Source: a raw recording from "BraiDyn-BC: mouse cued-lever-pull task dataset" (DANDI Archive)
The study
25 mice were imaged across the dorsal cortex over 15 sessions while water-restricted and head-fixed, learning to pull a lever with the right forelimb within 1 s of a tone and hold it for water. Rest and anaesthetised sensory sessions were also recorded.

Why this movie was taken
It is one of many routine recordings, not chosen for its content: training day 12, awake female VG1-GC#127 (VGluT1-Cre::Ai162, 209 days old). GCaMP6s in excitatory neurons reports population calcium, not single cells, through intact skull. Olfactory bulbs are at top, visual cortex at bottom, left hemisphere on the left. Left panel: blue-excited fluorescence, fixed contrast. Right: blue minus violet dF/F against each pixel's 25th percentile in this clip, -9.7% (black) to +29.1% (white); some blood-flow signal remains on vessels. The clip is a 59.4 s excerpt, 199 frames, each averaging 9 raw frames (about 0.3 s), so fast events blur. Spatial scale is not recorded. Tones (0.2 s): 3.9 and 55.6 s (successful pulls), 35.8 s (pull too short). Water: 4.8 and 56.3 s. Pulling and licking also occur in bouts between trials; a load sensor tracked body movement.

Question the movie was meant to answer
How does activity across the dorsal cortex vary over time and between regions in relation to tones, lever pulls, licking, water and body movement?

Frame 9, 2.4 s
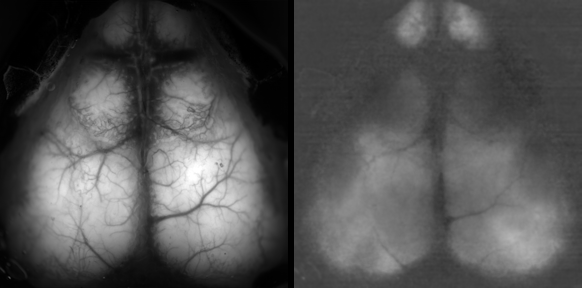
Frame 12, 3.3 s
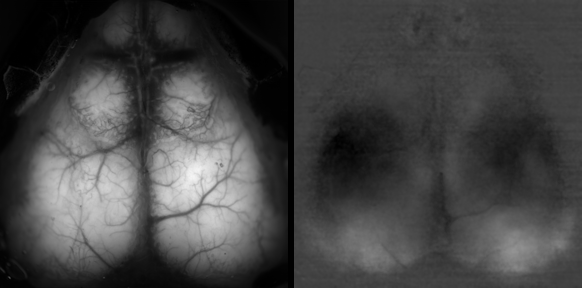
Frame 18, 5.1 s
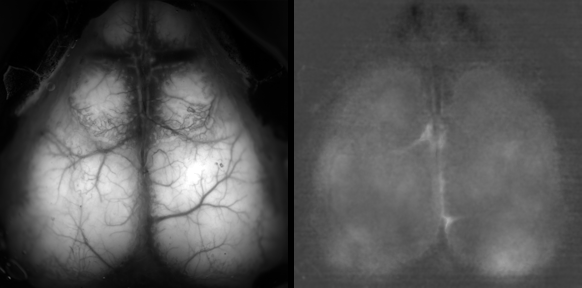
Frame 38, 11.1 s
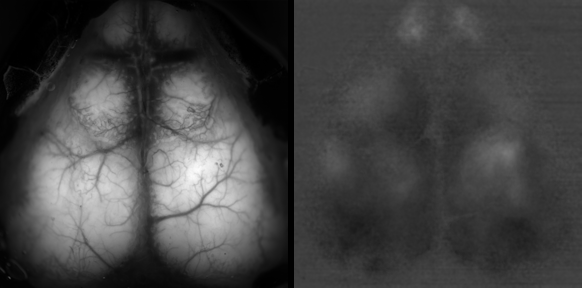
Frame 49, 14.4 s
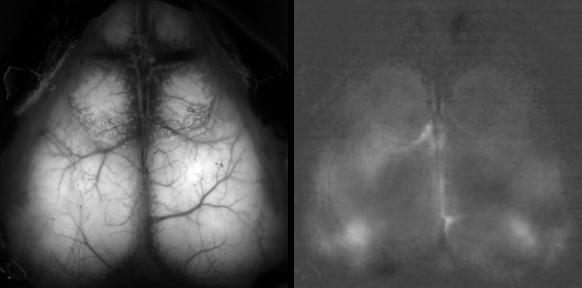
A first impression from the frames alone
All three tones arrive when limb cortex is low, and the two rewarded trials share a similar run-up. Seen: limb cortex is low just before the tones at 3.9, 35.8 and 55.6 s. Before both rewarded tones the cortex passes through a similar series: limb and visual areas with bright bulbs (1.5 and 51.6 s), bright posterior cortex with dark midline veins (2.4 and 52.5 s), then a somatosensory trough with residual visual foci (3.3 and 54.3 s). Recorded contacts had stopped 1.4 s or more before each tone. Inference: the task may give tones only after the animal is still, which the background does not state. If so, the pre-cue baseline is always a trough, and the apparent tone response includes recovery from it. If tones are random, the pattern could be coincidence or anticipation.

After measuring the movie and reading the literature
Tones come during enforced pauses, so cortex is usually low
The start tone is given only after the mouse has left the lever alone for about 3-4 seconds, so limb cortex has usually fallen to a low level by then, and in these few trials it was not measurably lower than in similar pauses that ended without a tone.

A mouse in this task earns a tone by leaving the lever alone. The paper's Methods give a 3-4 s interval, extended by another 3-4 s if it pulls. In five awake movies, 11 of 11 tones with an earlier logged pull came 3.3-4.4 s after it. The match is imperfect: 12 of 42 untoned pauses also reached 3.3 s, three of them beyond 4.0 s in one movie. Unlogged pulls or the counting of extensions might explain this, untested.

The low level is real. Before 3 of 3 main-movie tones limb cortex sits at the 14th-20th percentile of its own clip, in both hemispheres and with shifted boxes. Over all five movies it is below the median before 12 of 13 tones and at or below the 20th percentile before 9. So "always a trough" is too strong: one tone followed a spontaneous burst at the 72nd percentile. Averaging, excerpting and violet subtraction did not make it, though residual blood flow may add to its depth, untested.

The useful comparison is with pauses that end without a tone. They are as low: 21.4 (n = 28) against 20.8 (n = 11), p = 0.36; stratified by movie, +4.1 points, p = 0.50. Raw minima were lower before tones (p = 0.02), but matching pause length removes this (p = 0.29-0.60). Against my reading, both sessions of this mouse lean lower before tones (-5 and -12 points, p = 0.22), and the sample could hide a moderate effect. So anticipation is unsupported rather than excluded.

The rewarded run-ups resemble each other (0.56, 98.6th percentile), one pair only. Untoned windows match as well (0.58, 0.57), the best match is 0.9 s out of register, and a burst at 54.9 s occurs in the second only. The reader's trough at 54.3 s is actually +0.2%; the low comes at 55.2-55.5 s. Both rewarded tones followed long bouts; I infer bout history, untested.

Baseline choice changes the apparent first-tone rise from 12.8 to 5.3%. Passive rebound is weakly supported: on the one missed trial limb stayed flat until licking, although one other tone met an already rising trace.

The nearest paper opened, PMC9671502, reports limb traces before self-initiated pulls under a 3 s lockout and attributes oscillations to recent pulls. Resetting quiescence periods are established (PMC9631115). What remains new here is a small null comparison; the value is an analysis caution.

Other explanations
1. Anticipation or withholding lowers limb cortex further before tones (about 7%). For: same-mouse trend above (p = 0.22); lower pause minima before tones (4.6 vs 11.9, p = 0.02). Against: matching pause length removes the minima difference (first 2.4 s: 20.5 vs 18.3; 3.0 s: 10.6 vs 14.7; 3.3 s: 7.1 vs 9.8; p = 0.43, 0.29, 0.60). One uncorrected delay test in the other three mice is nominal (2.0 s, 17 vs 31, p = 0.04) but occurs 1-2 s before the tone and is not present in this mouse (39 vs 21, opposite sign).
2. A special pre-reward state (about 3%). 2 rewarded and 1 failed trial cannot test it; untoned windows match equally well.
3. Coincidence (about 1%). 0 of 10,000 shifts were as low over 13 tones; but this null ignores the task rule, so it separates only chance from structure. The first tone of each clip lies at 3.8-3.9 s or close to a fixed place, so clips were probably cut around tones (inference).
4. Residual blood flow contributing to trough depth (not exclusive). Blue-only fluorescence also contains absorption, so a check excludes creation by subtraction only. Violet frames are not in the movie: untested.

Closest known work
Nearest, opened in passages: PMC9671502. Same: wide-field imaging, lever pulls, 3 s no-pull lockout, limb cortex traces stereotyped before pulls, oscillations 'likely enforced by repetitive and stereotyped recent lever pulls', a negative phase before rewarded pulls after 15 s lockout. Differs: no tone, aligned to self-initiated pulls. Note it reports a pre-pull negative phase even after long lockout, which is a lead for rival 1.
PMC12307678 (opened): same data and the rule; no pause comparison in passages read.
PMC9631115 (opened, passages): stimulus only after a quiescence period that resets with wheel movement; wide-field imaging; no limb trough reported in passages read.
PMC8285666 (opened, passages): suppression of orofacial cortex while licking is withheld; stimulus-evoked, different cause.
PMC7758730, PMC11016285: abstracts only.
Left as new: only the small toned/untoned pause comparison in 5 clips, a null result with limited power.

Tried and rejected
Random-time null as evidence of anticipation: rejected, it ignores the task rule. Raw pause minima (p = 0.02): rejected after matching pause length. Run-up aligned to pull end: 0.0 vs 52.1 s gives 0.42, vs untoned 44.7 s gives 0.44; aligned to lick end: 0.63 vs 0.51, so here the pre-reward pair is somewhat higher under lick alignment. Midline-vein signal: noisy, peak r 0.35 with limb, not used. Map shape before tones vs untoned pauses: variable, r 0.17-0.87. Per-frame limb means before tones vs untoned pauses by movie: 16/20, 43/29, 33/23, 21/21, 5/20. ROI boxes set by eye, not atlas registered. Pauses within a movie are not independent. Averaging to 0.3 s and the excerpt could not create the low level but hide sub-0.3 s tone responses; percentiles are relative to one 59 s clip; the whole-session level is unknown.

